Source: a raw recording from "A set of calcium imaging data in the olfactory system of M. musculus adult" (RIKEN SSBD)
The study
In vivo two-photon GCaMP imaging of sensory neurons, their axon terminals in glomeruli, and mitral/tufted cells, comparing activity during nasal airflow (natural, artificial sniffing or continuous) and odors at several dilutions.

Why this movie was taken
It is one recording of that collection: mitral/tufted cells (dendrites in glomeruli, inferred), benzaldehyde 1:10000, one artificial sniff per 0.6 s (inferred). Both panels show the same 509 x 24 µm strip, 0.66 µm per pixel. Top: fluorescence (gray). Bottom: dF/F against the mean of 41-46 s: black no change, red +30%, yellow +80%, white +150% or more, blue -25%, cyan -50%. There are 188 frames, 0.106 s apart, covering 41.0-60.8 s of a 315 s recording. Odor onset is not recorded; about 48 s (first of six presentations) is inferred. Each frame averages 3 scans, leaving about six frames per sniff. The map is blurred (4 µm), detector offset is not subtracted, and motion and bleaching are uncorrected. No structure is labelled.

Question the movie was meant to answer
Does calcium in the strip change with the sniff cycle or around the inferred odor time, and if so where, when and in which direction?

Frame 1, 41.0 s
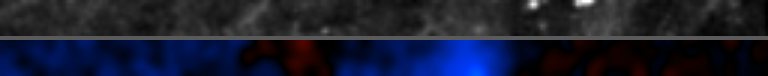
Mitral and tufted cells are the olfactory bulb's output neurons, and this strip probably crosses their apical dendritic tufts in several glomeruli. In each glomerulus, axons of sensory neurons sharing one odorant receptor release glutamate onto the tufts, while periglomerular and other local interneurons shape the response through inhibition. Calcium enters the dendrites with synaptic input and spikes, and GCaMP reports it with some lag. In other work, deodorized air pulsed through the rat nose is enough to pace some of these cells, probably because sensory neurons also respond to mechanical stimulation (PMC3027679). The experiment asks whether the presumed 0.6 s sniffs pace calcium here, and whether dilute benzaldehyde then raises, lowers or retimes it.

Odor is presumably still about 7 s away. Calcium is uneven: a domain roughly 50 µm across, about the size of a small glomerulus, sits about 20% below its own 41-46 s mean, nearly 30% at a small spot inside it, beside the group of very bright spots. Much of the tissue on its far side is mildly low, except for one slightly raised patch, while the tissue around the bright spots is near its mean. Since that mean covers many sniffs, the low domain must rise above it at other moments, so its activity probably fluctuates before odor. This could be a trough between sniffs, a slower spontaneous swing or tissue movement; one frame cannot separate them.

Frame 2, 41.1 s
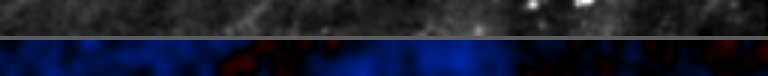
Calcium in the low glomerulus-sized domain has begun to climb back toward its mean. Its deficit shrank from roughly 20% to about 10% in 0.1 s, and a small spot within it, perhaps a dendritic branch or a cell body, brightened. The tissue on the far side did not share this recovery: it stays mildly low, in places slightly lower than before, and its raised patch has weakened and broken up. Such a local change argues against a strip-wide change in brightness. The very bright spots hold their place, so a large sideways shift is unlikely, though a small or axial movement remains possible.

One explanation is that a new volley of glutamate from airflow-driven sensory axons is depolarizing this glomerulus's tufts, with calcium entering faster than it is cleared. That is still a guess: one step could also be noise or spontaneous activity, and a sniff rhythm would have to bring the rise back about every six frames.

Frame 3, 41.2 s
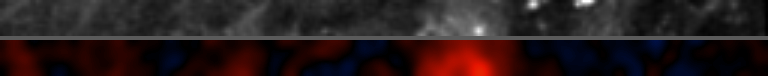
The mitral/tufted dendrites in the glomerulus-sized domain now take up calcium in a fast, shared surge: the domain goes from about 10% below its mean to roughly 20% above it in 0.1 s, and about 30% at its small spot, after the slower start in the previous step. Its diffuse neuropil brightens along with the small spots inside it, and the edge facing the very bright spots stays put, so many processes of one glomerulus probably received a synchronous glutamate volley. Such synchrony suits airflow-driven sensory axons, well before the presumed odor, but a spontaneous burst would look the same until it repeats.

The far-side tissue now also returns to near or slightly above its mean, one step after the domain began to recover. Its rise is much weaker, while tissue around the bright spots dips slightly. That contrast argues against a uniform brightness change, though axial movement could still contribute.

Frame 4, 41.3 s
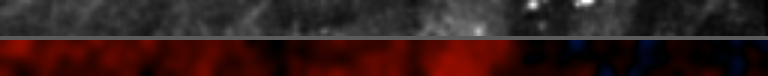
The tufts in the responsive glomerulus-sized domain are past their calcium peak, while the dendrites in the far-side tissue are still gaining calcium. The domain eases from about 20% to about 15% above its mean, and its small spot from about 30% to 15%, so calcium clearance now probably outpaces entry as the glutamate volley ends. The spot's loss of half its elevation in 0.1 s is brisk but possible for a fast GCaMP; local inhibition could help by cutting the volley short.

The far-side tissue meanwhile goes from a patchy near-mean level to a broad, mild elevation of roughly 10%, including places just below their mean one step ago. Its later, weaker rise could mean delayed or sparser sensory input, or slower recruitment of its cells. The tissue around the bright spots stays near its mean. Opposite changes in neighbouring regions argue against a uniform brightness change, but axial movement remains possible, and only repetition would show sniff pacing.

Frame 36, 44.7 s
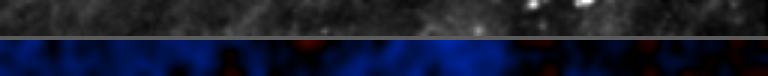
The mitral/tufted dendrites in the responsive domain have now repeated their calcium swing about every 0.6 s since 41.2 s, so the first surge was not a lone spontaneous burst. Each cycle peaks roughly 15-20% above the mean and bottoms about 20% below it. The latest falls to about 20% below at 44.6 s, 30% at the small spot, then recovers to about 10% below by 44.7 s. In the matched recording of this strip under continuous airflow, the same domain shows no such rhythm (about 1% against 20% here), so pulsed airflow is probably what paces it, through glutamate release that wanes between sniffs.

The far-side tissue follows the same rhythm at about half the strength: it is near its mean while the domain is already low at 44.5 s, and stays slightly under 10% low as the domain recovers. Its input may arrive later, or its calcium may be cleared more slowly. The very bright spots hold their place and their brightness through the cycle, which argues against the tissue moving with each sniff, though axial movement away from them is not fully excluded.

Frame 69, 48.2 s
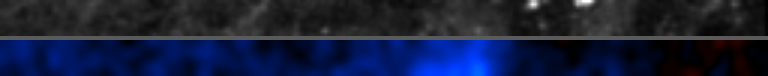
The mitral/tufted dendrites still cycle between high and low calcium, with no clear odor effect yet at the presumed onset. In the responsive domain, calcium falls from about 20% above its mean at 47.9 s to roughly 20% below it at 48.2 s, 30% at the small spot, about as low as the earlier troughs. The cycle has kept its 0.6 s period through these seconds, with peaks mostly near 20%, as expected if sensory glutamate release wanes between air pulses and clearance outpaces entry.

The fall starts around the small spot and the edge facing the very bright spots, so some processes may lose input or clear calcium sooner. The far-side tissue lags again, staying about 10% high as the domain falls, then dropping to about 10% low. Dendrites around the bright spots change little. Sniff-locked axial movement could still contribute. Odor may not have arrived, or dilute benzaldehyde may barely drive these glomeruli; one trough cannot tell.

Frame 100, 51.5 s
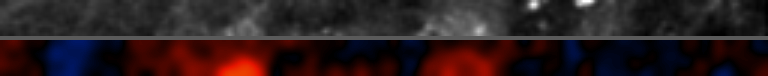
Several glomerulus-sized groups of mitral/tufted dendrites have given a strong response at the inferred odor time, so benzaldehyde probably arrived. At 48.8 s calcium rises first in two patches, one about 250 µm away in the far-side tissue and one about 100 µm away just past the bright spots, while the domain that led every sniff is still in its trough. By 49.1 s these two average roughly 90-115% above their means, the domain about 65%, and the tissue between the domain and the far patch 30-70%; a gap in the far-side tissue and the other end of the strip barely change. A second pulse peaks at 49.6 s, one sniff later, and nearly all is over by 50.1 s. This patchwork suits an odor activating a subset of receptor types. Continuous airflow gives the same patches and two pulses about 0.6 s apart, so sniffs alone do not explain the pulses; the odor itself may be pulsed.

Suppression follows: both early patches fall about 10% below their means, and the domain's next sniff peaks reach only about 10-15%, perhaps through interneurons, receptor adaptation or odor leaving. Then a different patch beside the oblique process, about 140 µm from the domain, rises to 40% at its core at 51.5 s. The same patch brightens late, from 50.7 s, under continuous airflow, so this is probably a delayed odor response or rebound from inhibition, expressed here sniff by sniff.

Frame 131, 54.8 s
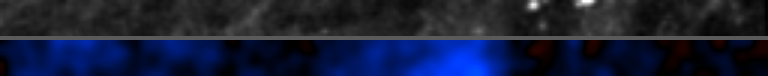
The late mitral/tufted response beside the oblique process returns with each sniff and then fades, while the strip's basic cycle continues. That patch rises to about 30% at 51.5, 52.1 and 52.7 s, then to about 20% at 53.3 s and 15-20% by 54.4-54.6 s, when it no longer stands out from its neighbours. Each sniff thus seems to re-express a slowly decaying change in this one glomerulus-sized patch. Under continuous airflow the same patch shows one smooth hump at this time, which makes a purely spontaneous fluctuation unlikely. Lingering odor, slow disinhibition or rebound excitation could sustain it; the movie does not tell which.

The far patch that responded most to the odor climbs back from about 8% to 3% below its mean, averaged over each sniff. The responsive domain regains its sniff peaks, from about 10% at 52.1 s to nearly 20% at 53.8 s, so whatever weakened its airflow response wears off. It falls again from about 17% above its mean at 54.4 s to 20% below by 54.8 s, nearly 30% at the small spot. The far-side tissue lags slightly, staying high at 54.6 s, then dropping to about 10% low. Dendrites around the steady bright spots change little.

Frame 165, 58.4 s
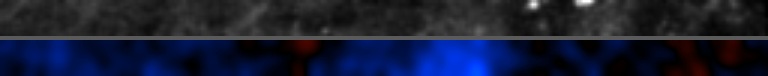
The mitral/tufted dendrites are nearly back in their pre-odor cycle. In the responsive domain, calcium has gone on rising and falling every 0.6 s, and it drops from roughly 20% above its mean at 58.0 s to about 7% below at 58.3 s and 20% below at 58.4 s. The small spot dims with the surrounding neuropil, as expected if shared glutamate input wanes and clearance takes over. The domain's peaks average about 15%, a little under their pre-odor size, but overall fluorescence has also declined by a few percent, so bleaching may account for part of this.

The patch beside the oblique process now peaks at only about 10-15% each sniff, close to its pre-odor size, so its late response has essentially decayed. It again trails slightly, still raised at 58.2 s as the responsive domain falls.

Dendrites just past the bright spots are slightly low at 58.0 s and patchily raised at 58.3 s. They follow the same rhythm weakly, at about 3%, and roughly a quarter cycle after the domain. Later input or local inhibition could set this phase, and so could residual sniff-locked axial movement.

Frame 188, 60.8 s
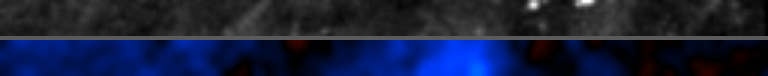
The mitral/tufted dendrites end this excerpt still cycling with the presumed sniffs. Calcium in the domain falls from about 10% above its mean at 60.5 s to near it at 60.6 s and about 25% below at 60.8 s, its small spot lowest at 30%. This trough comes four presumed sniffs after 58.4 s and is slightly deeper. The far-side tissue is still about 8% high at 60.6 s and ends about 10% low. It trails the domain clearly on the falling phase, by about one frame, but hardly on the rise, so the average delay is only about 0.05 s. Slower clearance would fit that shape at least as well as later input.

Processes beside the oblique process reach about 20% at 60.5 s, slightly more than in the preceding sniffs, which is within ordinary cycle-to-cycle variation.

Calcium here thus probably follows airflow-driven glutamate input, strongest in one glomerulus-sized domain, and no further odor-like burst interrupts it. The very bright spots stay steady in place and brightness, which argues against sniff-locked movement as the main cause, though axial movement away from them cannot be fully excluded.

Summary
Sensory axons release glutamate onto mitral/tufted tufts, local interneurons shape the response, and GCaMP reports the dendritic calcium. Before odor, one glomerulus-sized domain swings from about 20% below to 20% above its mean every 0.60 s (about 30% either way at its small spot). Far-side tissue follows at half that size or less and about 0.05 s later on average; tissue just past the bright spots follows very weakly, about 0.14 s later. The same strip under continuous airflow has almost no such rhythm.

At 48.8 s a patterned response begins, in a far patch and a patch past the bright spots, while the domain is still in its trough. At 49.1 s these average about 115% and 90%, the domain about 65%, and other tissue 30-70%, while a gap and the other end stay flat. A second pulse peaks at 49.6 s and nearly all ends by 50.1 s. The two leading patches then dip about 10%, and the domain's sniff peaks shrink for about 3 s. From 51.4 s a different patch beside the oblique process rises with each sniff, about 30% for three sniffs, and fades by about 55 s. Ordinary cycling continues to 60.8 s.

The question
Yes, calcium changes with both. With the presumed sniff, it rises and falls throughout, most strongly in one domain. The missing rhythm under continuous airflow supports airflow pacing. The bright spots' steady place and brightness argue against movement, but no airflow trace is available and axial movement away from them is not excluded.

Around the inferred odor time, calcium increases strongly in several glomerulus-sized patches from 48.8 to about 50.1 s, decreases mildly in two of them afterwards, and rises late in one other patch. The same patches, two pulses and late rise appear under continuous airflow, so benzaldehyde is the likely cause. Onset was not recorded, and the excerpt holds one presentation, so latency and reliability remain unknown.

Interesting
1. The odor response has two pulses about 0.6 s apart, even without sniff pulses. The odor may be delivered in pulses, or the circuit may produce a second wave. Sure of the event, unsure of the cause. Record odor at the nose and vary its pulse interval independently of airflow.

2. One patch responds late, when the others are at or below baseline. Disinhibition, rebound (reported for tufted cells in work cited by PMC8127944) or lingering odor could explain it. Fairly sure it is odor-related, because continuous airflow repeats it; unsure of the mechanism. Image sensory terminals and glutamate release in the same glomerulus.

3. The domain's sniff peaks fall from about 19% to 12% after the odor and recover partly within 3-4 s, which bleaching alone would not do. Presynaptic inhibition, postsynaptic inhibition or receptor adaptation might weaken airflow input. Moderately sure, from one presentation. In other work, GABA-B block increased inhalation-linked glutamate release onto these dendrites (PMC8578712), so compare recovery with and without it across all six presentations.

